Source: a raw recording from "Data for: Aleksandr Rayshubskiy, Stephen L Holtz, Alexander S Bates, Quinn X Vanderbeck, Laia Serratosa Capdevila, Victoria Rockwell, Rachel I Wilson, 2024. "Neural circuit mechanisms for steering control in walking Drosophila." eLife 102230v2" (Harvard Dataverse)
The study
Work on steering in walking Drosophila. This archive holds 177 two-photon trials of the central complex, from four experimental and four control flies. Puffs from a pump (presumably ATP) were apparently meant to activate P-EN1 neurons through the ATP-gated channel P2X2 while E-PG compass neurons were imaged; controls lack the P-EN1 driver. This design is inferred from file and folder names.

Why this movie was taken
It is one trial of that collection, not chosen for its content. The fly is alive, inferred to be tethered on a ball. Top: green is inferred GCaMP6f in E-PG neurons (brighter when calcium rises); magenta is the red detector, source unknown. Bottom: green dF/F of the same field, black-red-yellow-white for 0 to 4.0, relative to each pixel's 20th percentile. The neuropil is not named (possibly the ellipsoid body seen obliquely). There are 250 frames, 0.2421 s each, covering 0 to 60.5 s. Inferred puffs: 2.9, 20.1, 32.7, 46.6 and 56.4 s. Each frame averages 3 volumes of 16 planes, so depths overlap; smoothed, no motion correction. Scale, orientation, puff site and dose are unknown; walking is not shown.

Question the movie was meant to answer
Does the level or location of the green signal change over the trial, and is any change related in time to the puffs?

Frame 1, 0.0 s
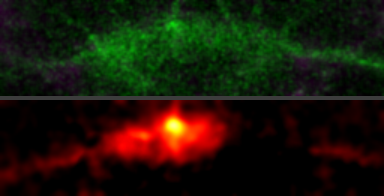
E-PG compass neurons already carry a localized patch of activity before any puff. GCaMP6f dF/F is highest in a small spot near the crest of the arched neuropil and elevated in the arbor around it and down one flank, while the opposite flank sits near its own baseline. Raw fluorescence spans both flanks, so the quiet side contains E-PG processes that are simply less active. Thin processes leaving both ends are weakly raised; they may be neurites running to or from the arbor, though the frame cannot identify them.

In other work, each E-PG neuron fills a wedge of the ellipsoid body, and local excitation with broad inhibition keeps one calcium "bump" that encodes heading. E-PGs excite P-EN1 neurons in the protocerebral bridge; P-EN1s also receive turning signals and project back to the ellipsoid body with an offset, so they push the bump around as the fly turns. If this field is the ellipsoid body seen obliquely, the patch is probably that bump, with overlapping depths merging front and back of the ring.

ATP puffs should depolarize P2X2-expressing P-EN1s and so test whether they can move or reshape it. The first is due at 2.9 s, so the present pattern is spontaneous, and unseen walking could also shift it.

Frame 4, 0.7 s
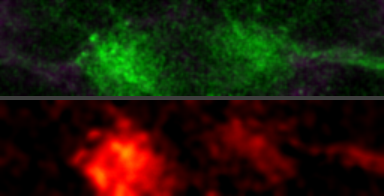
The E-PG population moved its activity by itself: the bump left the crest and settled in the flank that was already partly active. By 0.2 s crest dF/F had collapsed while the flank rose in both raw fluorescence and dF/F and spread toward its lower edge; it then stayed there through 0.7 s. So one fast step was followed by a hold, as if E-PGs of neighbouring wedges took over while the crest cells were inhibited. In walking flies, turns drive such shifts through P-EN1s, so an unseen turn is the likeliest cause; the first puff is still two seconds away.

The crest's fall within one frame is quick for GCaMP6f, so tissue movement in depth may add to it, although the flank's edge spot and the far neurite hardly shift. By 0.7 s the opposite flank also rises, weakly. This may be a second, weaker zone of activity or part of the ring seen through overlapping depths.

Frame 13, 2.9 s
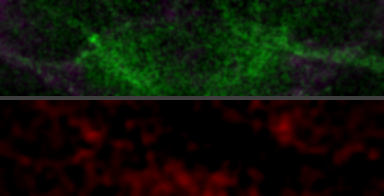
The E-PG population kept its bump in one flank until about 1.9 s, then lost it before the puff could have acted. Flank dF/F was already lower at 2.2 s, mostly gone by 2.4 s and near baseline at 2.9 s. Such a fall fits E-PGs ceasing to fire and GCaMP6f releasing calcium. The arbor and its edge spot stay in place in raw fluorescence, which argues against tissue movement as the main cause.

The last raised tissue lies low in the flank at 2.4 s, and faint activity remains along the lower edge between the flanks at 2.9 s. The bump has therefore either weakened everywhere or rotated toward wedges cut off by the field; the frames cannot separate these. In other work the heading signal persists even when a fly stands still in darkness (PMC9477501), so a halt alone would be a weak explanation for a complete loss.

The opposite flank peaked near 1.0 s and faded by 1.9 s while the main bump stayed strong, so it was probably a separate weak zone rather than the bump blurred through depth. The neurite beside it dimmed too, suggesting they are connected.

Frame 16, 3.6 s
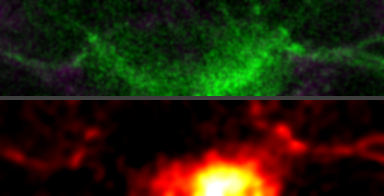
The E-PG population rebuilds a strong bump right after the puff, low in the flank next to the forking neurite, across from where the earlier bump faded. Faint activity along the lower edge becomes a broad rise by 3.2 s, then a compact peak at 3.4 s that nears the top of the dF/F scale at 3.6 s. Raw fluorescence brightens there too, while the other flank dims slightly, so calcium is rising locally rather than everywhere. The edge knots and forking neurite rise more weakly; a small focus shift may sharpen them, but is unlikely to produce the main peak.

The onset within about a frame of the puff fits ATP opening P2X2 in P-EN1s, which would excite E-PGs in particular wedges, with inhibition keeping others quiet. However, faint activity was already there at 2.9 s, so a bump rotating along the lower edge, perhaps during a turn, would look similar. Later puffs will test this. The field cuts off the lower edge, so the bump's true centre may lie outside it.

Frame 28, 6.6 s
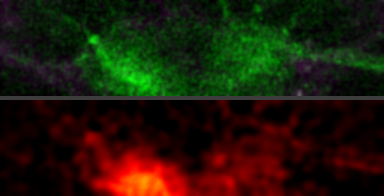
The E-PG population held its puff-associated bump only briefly, then lost it and built a new one in the flank that was active before the puff. At 4.1 s the bump is still strong and reaches further up its flank. By 4.6 s it has fallen to a weaker band with two peaks along the lower edge, and at 5.6 s little remains. The edge knots and neurites are still raised at 4.6 s, so a focus shift does not explain the bump's fall, though it may explain their later fading.

The decline fits ATP clearing and P-EN1 drive ending, with GCaMP6f releasing calcium, but a turn or halt could do the same. By 6.6 s the other flank is bright in raw fluorescence and dF/F, about 3.7 s after the puff. E-PGs there either inherited a bump passing below the field or restarted one, perhaps guided by persistent heading cues. Such a rise without a new puff weakens the case that the 3.6 s bump required one.

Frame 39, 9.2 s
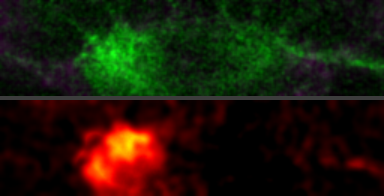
The E-PG population has concentrated its activity in the flank that was active before the puff. Between 6.6 and 7.0 s the low patch spread up through most of that flank and its dF/F rose sharply, while the opposite flank fell to baseline. This fits a bump rotating in from the lower edge, or growing, as inhibition silences competing wedges. Coming more than 4 s after the puff, it is more likely the network's own activity, perhaps with an unseen turn, than direct ATP drive.

The bump then kept its flank while its strength varied: high until about 7.8 s, much weaker at 8.3 s, and back near its earlier strength at 8.5 s. Changing walking speed could cause this. By 9.2 s the lower flank had fallen to about half its 8.5 s level while the upper flank stayed strong, so the bump was edging toward the crest, as a slow turn would produce. The edge knots fade along with the lower flank, as expected if they are processes of those E-PGs, although a depth shift could contribute.

The neurite beyond the opposite flank remains raised although that flank is quiet, which weakens my earlier suggestion that they are connected.

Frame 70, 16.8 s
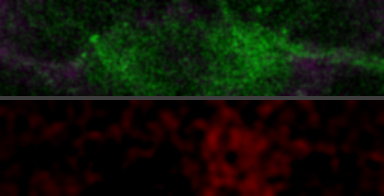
The E-PG population changed both the strength and the location of its bump without any puff, the next being due at 20.1 s. The established flank weakened by 10.2 s, and near 11.0 s its strongest activity was briefly a small spot on the crest. That spot faded by 11.7 s, leaving faint activity in the old flank and a small patch along the lower edge toward the opposite flank. The bump completed neither move. The first flank recovered to a broad, moderate level by 13.8 s and held it until about 15.6 s, below its 9.2 s peak. By 16.2 s it had fallen to baseline, and by 16.8 s the opposite flank was weakly active, also in raw fluorescence. The persisting edge knot argues against tissue movement as the sole cause.

Waning and regrowth in place suggest changing E-PG drive, perhaps as walking slowed and resumed. The brief visit to the crest looks like a bump rotating out and back, as a small turn would produce, and an unseen turn could also explain the final switch.

Although this last flank is the one that lit up after the first puff, the new activity is about a tenth as strong and spread over the flank instead of peaking low in it, so it is a poor match for that surge.

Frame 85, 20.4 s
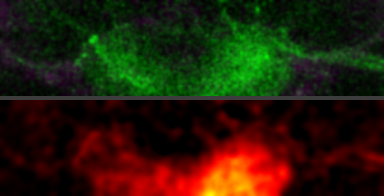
The E-PG population again built a strong bump low in the flank beside the forking neurite, within about 0.3 s of the second puff. This repeats the place and timing of the first response, so it strengthens the case that P-EN1s, opened to ATP by P2X2, drive E-PGs in particular wedges. The rise is far larger than anything that flank did unprompted, and raw fluorescence brightens too. A lower dF/F band runs along the lower edge into the opposite flank, perhaps from wider recruitment or a bump caught moving.

Before the puff, the responding flank's own activity grew to a moderate level by 17.3 s, then gave way within a few frames to the opposite flank, which led from 17.5 s and was strong from 18.5 to 19.2 s, as expected if wedges compete through inhibition. That bump dipped sharply at 19.6 to 19.9 s but had rebuilt to most of its strength by 20.1 s, as the puff was delivered. The response therefore met an established bump and replaced it within one or two frames. Unlike at the first puff, the old bump was not lost beforehand. A coincident turn remains possible.

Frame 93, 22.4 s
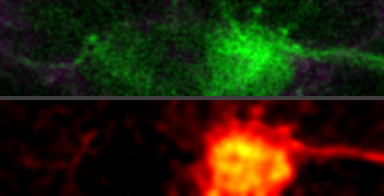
The E-PG population first strengthened its puff-associated bump, then shifted it up the flank instead of losing it. From 20.7 to 21.4 s dF/F tops the scale low in the flank, while the weak activity higher in the opposite flank disappears, as if the dominant wedges silenced it. About a second of strong activity fits brief ATP drive through P-EN1s. By 21.6 s the bump is weaker, centred nearer the middle of the lower edge.

By 22.1 s that edge activity is falling and E-PGs higher in the flank take over; at 22.4 s they fill it toward the crest. This reversal probably reflects the end of P-EN1 drive or a turn. After the first puff the bump faded within about two seconds, so the onset repeats better than the aftermath.

Edge knots and neurites on both sides brighten with the low-flank surge and fade as the bump climbs. In other work one ellipsoid-body bump feeds both halves of the protocerebral bridge (PMC9477501), so active E-PG processes on both sides are expected. The tissue hardly moves in the image plane during this step, and the opposite flank falls as this one rises, so real redistribution is the better reading, although a small depth shift cannot be excluded.

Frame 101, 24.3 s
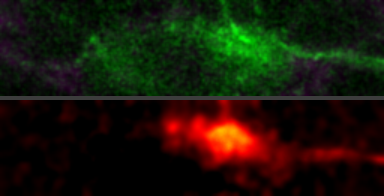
The E-PG population is moving its bump up the flank toward the crest while narrowing and weakening it. The lower edge is the first to fade, between 22.6 and 23.1 s, leaving a main peak in the upper flank and a smaller one at the outer margin. By 24.3 s that outer spot has nearly gone, and moderate activity has spread past the upper flank into the crest. The opposite flank stays at baseline throughout. Gain on the crest side with loss on the outer side is what rotation across neighbouring wedges would produce, and is unlike the abrupt step near 0.2 s. About 4 s after the puff, an unseen turn or the network's own drift is likelier than lingering ATP.

The bump dropped by about a third at 24.1 s and recovered one frame later, now with the crest included. The neuropil did not move sideways at that step, so this may be a real pause in drive before the bump advanced, but one averaged frame is too little to exclude a change of depth. A process above the flank also rises, perhaps an active E-PG neurite.

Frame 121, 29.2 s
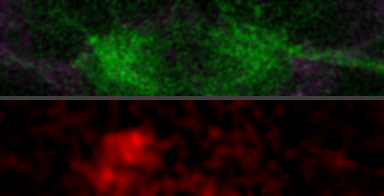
The E-PG population first carried its bump on to the crest at renewed strength, then lost it without a puff and kept only weak activity that changed flanks. At 24.5 to 24.8 s the bump brightened again, with its peak at the junction of upper flank and crest. By 25.0 s it was weaker and had spread as a thin arc over the crest; by 25.5 s the arc reached the upper opposite flank, extending the crest-ward drift seen at 24.3 s. By 26.0 s it had collapsed, leaving faint patches in both flanks. The original flank partly recovered at 26.7 s, faded by 27.5 s and recovered again at 28.4 s; by 29.2 s the opposite flank held the only clear patch, with raw fluorescence there also brighter.

This low, unsettled level fits reduced E-PG drive, with neither set of wedges winning the inhibitory competition for long. Unseen turns could also shift the bump. In other work the heading signal persists in standing flies (PMC9477501), so a halt alone would not scatter it. The process above the original flank rises and falls with that flank and the crest, as an active E-PG neurite would. About 9 s after the puff, lingering ATP is an unlikely cause.

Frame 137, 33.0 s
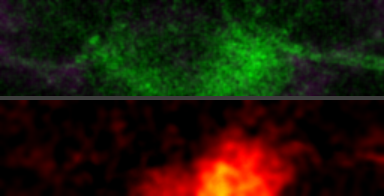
The E-PG population has again jumped to a strong bump low in the flank that answered the first two puffs, within 0.3 s of the third. At 33.0 s dF/F peaks there, with a weaker lobe along the lower edge toward the other flank, and raw fluorescence brightens too. The three bumps began in nearly the same place, although a heading bump could arise anywhere. This further favours P-EN1s, opened to ATP by P2X2, driving E-PGs in particular wedges over chance turns, though controls would be needed to exclude a reaction to the puff itself.

Before it, E-PGs in the opposite flank held a moderate bump from 29.9 to 31.8 s, broken by a dip at 30.5 s when weak activity appeared on the crest. The bump then faded step by step and was gone by 32.3 s, leaving only faint activity, some of it low in the responding flank. The bump was thus absent before the first and third puffs but had rebuilt in time for the second. Similar dim spells occurred far from any puff, for example near 16.5 and 26 s, so loss beforehand is probably coincidence and not part of the response. In this case ATP drive did not need an existing bump to displace.

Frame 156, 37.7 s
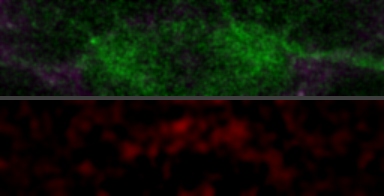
The E-PG population repeated much of its second-puff sequence: a surge low in the flank, a shift up that flank, then silence. dF/F tops the scale at 33.8 s and is still strong at 34.5 s. By 35.5 s the lower edge is quiet, and the activity sits in the upper flank with a smaller peak at the outer margin, the two-peaked pattern seen near 23 s. My view that the aftermath repeats poorly therefore needs softening: two of three puffs now show this upward shift, about 2 to 3 s after onset. It probably reflects P-EN1 drive ending and the ring circuit resettling. The edge knots and one branch of the forked neurite fade over the same second, as processes of the low-flank E-PGs would when that activity ends; the tissue itself hardly moves in the image plane.

The bump then edged toward the crest less far than before: near 36.6 s the crest was moderately active while the outer peak waned. It did not cross. Both peaks weakened together through 36.9 s, perhaps one bump seen at two depths, and were nearly gone at 37.7 s. The neurite beyond the flank keeps its course, so falling E-PG calcium is likelier than tissue movement.

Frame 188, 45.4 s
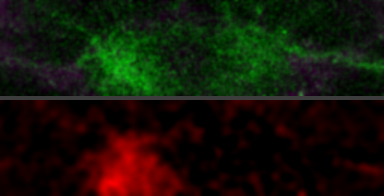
The E-PG population drifted out of silence without a puff and ended with a moderate bump in the flank opposite the one that answers ATP. At 38.9 s both flanks were only faintly raised; by 40.3 s the opposite flank led, and between 41.3 and 41.8 s its activity climbed until a crest spot was the strongest point. It slipped back into the flank by 42.3 s, then weakened and became diffuse at 42.8 s. At 43.7 s activity returned on the crest alone, widened by 44.2 s into a thin arc joining both flanks, much as at 25.0 s, and moved into the upper opposite flank by 45.0 s before E-PGs low in that flank took over by 45.4 s.

This fits weak E-PG drive that lets the bump wander until one set of wedges wins, perhaps as walking resumes. The passage from crest through upper to lower flank is what rotation over neighbouring wedges would produce. The tissue shifted slightly sideways near 43.6 s, but the crest activity outlasted that shift.

The bump remains well below the puff-associated peaks. E-PGs also favoured this flank before most earlier puffs, so the one due at 46.6 s tests whether the switch recurs.

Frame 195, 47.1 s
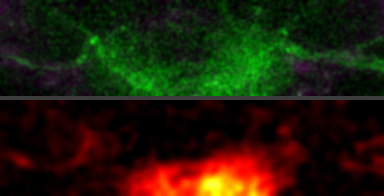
The E-PG population let go of a strong bump in one flank and formed a stronger one low in the flank that answered the earlier puffs. The first bump strengthened without a puff by 45.7 s and was still strong at 46.7 s, about when the puff is due. At 46.9 s it was much weaker and had joined faint activity along the lower edge; by 47.1 s that edge was bright, peaking on the inner side of the responding flank, with a weaker lobe toward the old one.

The loss did not precede the puff here, so it is not a necessary part of the response. ATP-opened P2X2 in P-EN1s probably drove the new wedges while inhibition silenced the old ones, so the drive can displace an established bump. Averaged volumes cannot separate sliding from a jump, and a turn remains possible. Neurites on both sides brighten as the new bump forms, which active E-PG processes would do; the tissue stays nearly still in the image plane, and a depth shift could not easily explain opposite changes in the flanks.

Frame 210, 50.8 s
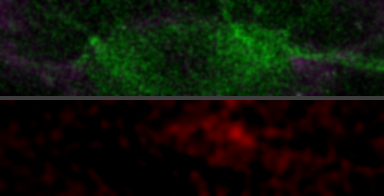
The E-PG population carried the fourth response through the surge, upward shift and fade seen after puffs two and three. By 47.6 s, about 1 s after the puff, dF/F tops the scale low in the responding flank. At 48.4 s it is still strong but confined to the lower edge, with a second lobe toward the opposite flank. By 49.1 s it has dropped sharply and spread up the flank, reaching only about a third of the level the upper flank held after the second and third puffs, and by 50.8 s only a faint patch is left near the crest. This fits P-EN1 drive ending as ATP clears, with the ring circuit briefly holding a weak bump in neighbouring wedges.

Edge knots and neurites on both sides stand out at 47.6 and 48.4 s, then fade as the lower edge does. They follow low-flank activity after each puff, as processes of the recruited E-PGs would, and the tissue hardly moves in the image plane. A puff-linked depth shift is therefore not required, though averaged planes cannot exclude one. The strongly one-sided peak at 47.6 s favours a real local calcium rise.

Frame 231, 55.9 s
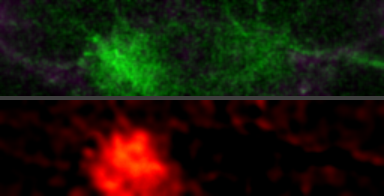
The E-PG population rebuilt its bump without a puff and carried it over the crest into the flank opposite the one that answers ATP. After near silence at 51.5 s, a thin arc joined the upper responding flank to the crest, with its strongest point on the crest at 52.5 s. The bump then hesitated: at 52.7 to 53.0 s the responding flank was again the stronger. A faint arc spanned both flanks at 53.2 s, the upper opposite flank had taken over by 53.5 s, and by 54.2 s it was strong down to the lower edge. This path fits a back-and-forth rotation through neighbouring wedges better than a single jump, as small opposing turns would produce. The arc at 44.2 s was probably a similar crossing. Nearly 6 s after the previous puff, a turn or renewed walking is likelier than lingering ATP.

The bump looked weaker and patchy from 54.7 to 55.4 s. The whole tissue jerked sideways at 54.7 to 55.2 s, the largest movement so far, which can make edges and neurites look active; but the bump was weakest slightly later, with faint activity along the lower edge, so drive probably dipped too. By 55.9 s it is strong again and the responding flank is quiet, shortly before the puff due at 56.4 s.

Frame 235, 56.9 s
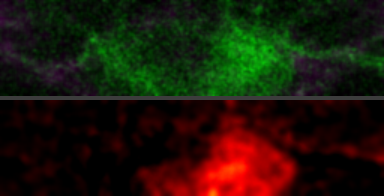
The E-PG population let its bump leave the old flank over the crest, then produced a fifth strong response low in the flank that answered the earlier puffs. The old bump was already weaker by 56.1 s and trailed onto the crest; by 56.4 s, about when the puff is due, its strongest point was a small crest spot. At 56.6 s only a weak arc remained, reaching toward the responding flank, much like the earlier crossing in reverse, so an unseen turn probably began the move.

By 56.9 s, about 0.5 s after the puff, dF/F peaks at the lower edge and fills much of the responding flank, with raw fluorescence brighter there and the crest quiet. That jump low in the flank, with a lobe toward the old one, fits ATP-driven P-EN1s recruiting particular wedges better than the crest bump simply rotating on, though a fast rotation between frames remains possible.

The five puffs found the network in different states: no clear bump at the first and third, a rebuilding bump at the second, a strong one at the fourth and one on the move here. The similar response each time suggests that loss beforehand is coincidence, not part of the drive.

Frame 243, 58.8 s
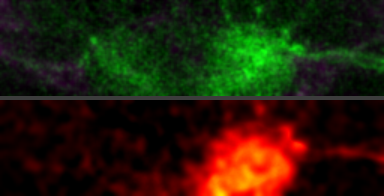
The E-PG population carried its fifth response through the same surge and upward shift seen after puffs two to four. dF/F climbed to the top of the scale low in the flank by 57.6 s, about 1.2 s after the puff, and stayed there at 57.8 s. A lobe along the lower edge then grew into a second peak toward the opposite flank at 58.1 s, much as at 48.4 s, before fading by 58.6 s. By 58.8 s E-PGs higher in the flank had gained activity while the lower edge fell.

This fits ATP-driven P-EN1s holding E-PGs active for about a second, perhaps recruiting two sets of wedges, before the ring circuit resettles into one bump. Edge knots and neurites on both sides are brightest from 57.6 to 58.1 s, together with the low-flank surge, as processes of the recruited E-PGs would be. The tissue was still settling slightly after its jerk near 55 s, so small movements may colour details, but they are too small to produce the surge, and the second peak kept growing after the knots had brightened.

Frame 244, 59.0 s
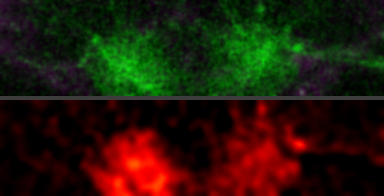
The E-PG population abruptly handed its activity from the puff-responding flank to the opposite one, about 2.6 s after the fifth puff. Within one frame E-PGs in the opposite flank rose from near baseline to a broad, fairly strong patch, while dF/F in the responding flank fell to a weak, diffuse level. Raw fluorescence changed the same way. The crest and most tissue between the flanks stayed quiet, so this looks more like a jump than the ordered crossing near 53 s, although a fast move or one along the cut-off lower edge would be missed.

As P-EN1 drive wanes, mutual inhibition could let the other wedges win, perhaps helped by heading cues, since this flank held the bump at 55.9 s; an unseen turn is also possible. The residual signal in the responding flank probably reflects slow GCaMP6f decay and volumes averaged across the switch. The neurite beyond that flank also blurs, so a depth shift may exaggerate its drop, but not easily the opposite rise. Upward shift then fading is therefore not a fixed aftermath.

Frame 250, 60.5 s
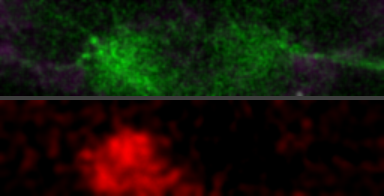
The E-PG population completed its handover, leaving one bump in the flank opposite the one that answers ATP, then let that bump weaken in place. By 59.3 s this flank had strengthened further while dF/F in the responding flank was nearly gone. That fast loss supports reading the 59.0 s residue as fading calcium and volumes averaged across the switch, not a second stable bump. The winning wedges probably silenced the others through inhibition once P-EN1 drive ended.

The bump held until about 59.8 s and fell to a moderate level by 60.5 s without clearly moving. The edge knots beside it stay distinct, so E-PG drive probably fell, perhaps as walking slowed.

Over the trial, all five puffs were followed within about half a second by a surge low in the same flank, which favours a puff-linked effect. One trial from each of two control flies without the P-EN1 driver showed no consistent surge, so P-EN1 drive is the likeliest cause. E-PGs also shifted their bump repeatedly without puffs, and walking data are still needed to separate those shifts from turns.

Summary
E-PG neurons normally hold one calcium bump that encodes heading. In other work, local excitation and broad inhibition maintain it, and P-EN1 neurons move it during turns. Here the bump was already active at 0.0 s, near the crest, then jumped into one flank and faded by 2.9 s. After each inferred puff, a strong bump formed low in the opposite flank (3.6, 20.4, 33.0, 47.1 and 56.9 s), lasting about one to two seconds. It then faded (first puff), climbed the flank (second to fourth, only weakly after the fourth) or began climbing before abruptly switching flanks at 59.0 s (fifth). P-EN1s opened to ATP by P2X2 probably drive these wedges while inhibition silences the rest.

Between puffs, E-PGs kept changing on their own: the bump strengthened and weakened in place (6.6 to 15.6 s), became weak and unsettled (26 to 29.2 s) and passed over the crest (24.3 to 25.5, 43.7 to 45.2 and, after hesitating, 52.2 to 53.7 s). The trial ended with a moderate bump in the flank opposite the responding one (60.5 s).

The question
Answered for this trial: E-PG calcium clearly changes in both level and location, and the changes are related in time to the puffs. All five were followed within about half a second by a surge low in the same flank, where raw fluorescence rose roughly three- to fourfold. At 20.4 and 47.1 s the surge displaced a bump held elsewhere. In two other trials of this fly all nine puffs gave a surge in the same region; one trial from each of two control flies lacking the P-EN1 driver gave no consistent one.

Not every change is puff-linked, because large shifts also occurred without puffs (0.2, 6.6, 53.5 s). The cause is still inferred: puff times and contents are not recorded directly, walking is unseen, and controls may differ in dose or site. The tissue hardly moved in the image plane at the puffs; the one large jerk (54.7 to 55.2 s) came without one. Depth shifts cannot be excluded, but opposite changes in the two flanks favour real redistribution.

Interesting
1. The surge begins in nearly the same place whatever the bump was doing before. ATP may reach a fixed subset of P-EN1s and so impose a particular heading. Confident of the place, fairly confident of a P-EN1 cause because the control trials lack it. Moving the pipette along the protocerebral bridge should move the surge.

2. The puffs met different network states: no clear bump (first, third), a rebuilding bump (second), a strong bump (fourth) and a bump moving over the crest (fifth). A similar surge from each suggests strong external drive that overrides the ring's own state. Moderate confidence, with five puffs. Puffing at chosen bump positions, with smaller doses, would show when the bump can resist.

3. After puffs two to four, activity climbed the flank about two to three seconds after onset; after the fifth it began to, then switched flanks. The ring may be resettling, perhaps toward a remembered heading. Moderate to low confidence, because turns are unseen and depths overlap. Volumes kept plane by plane, with ball tracking and a controlled visual cue, would separate resettling from turns and tissue movement.

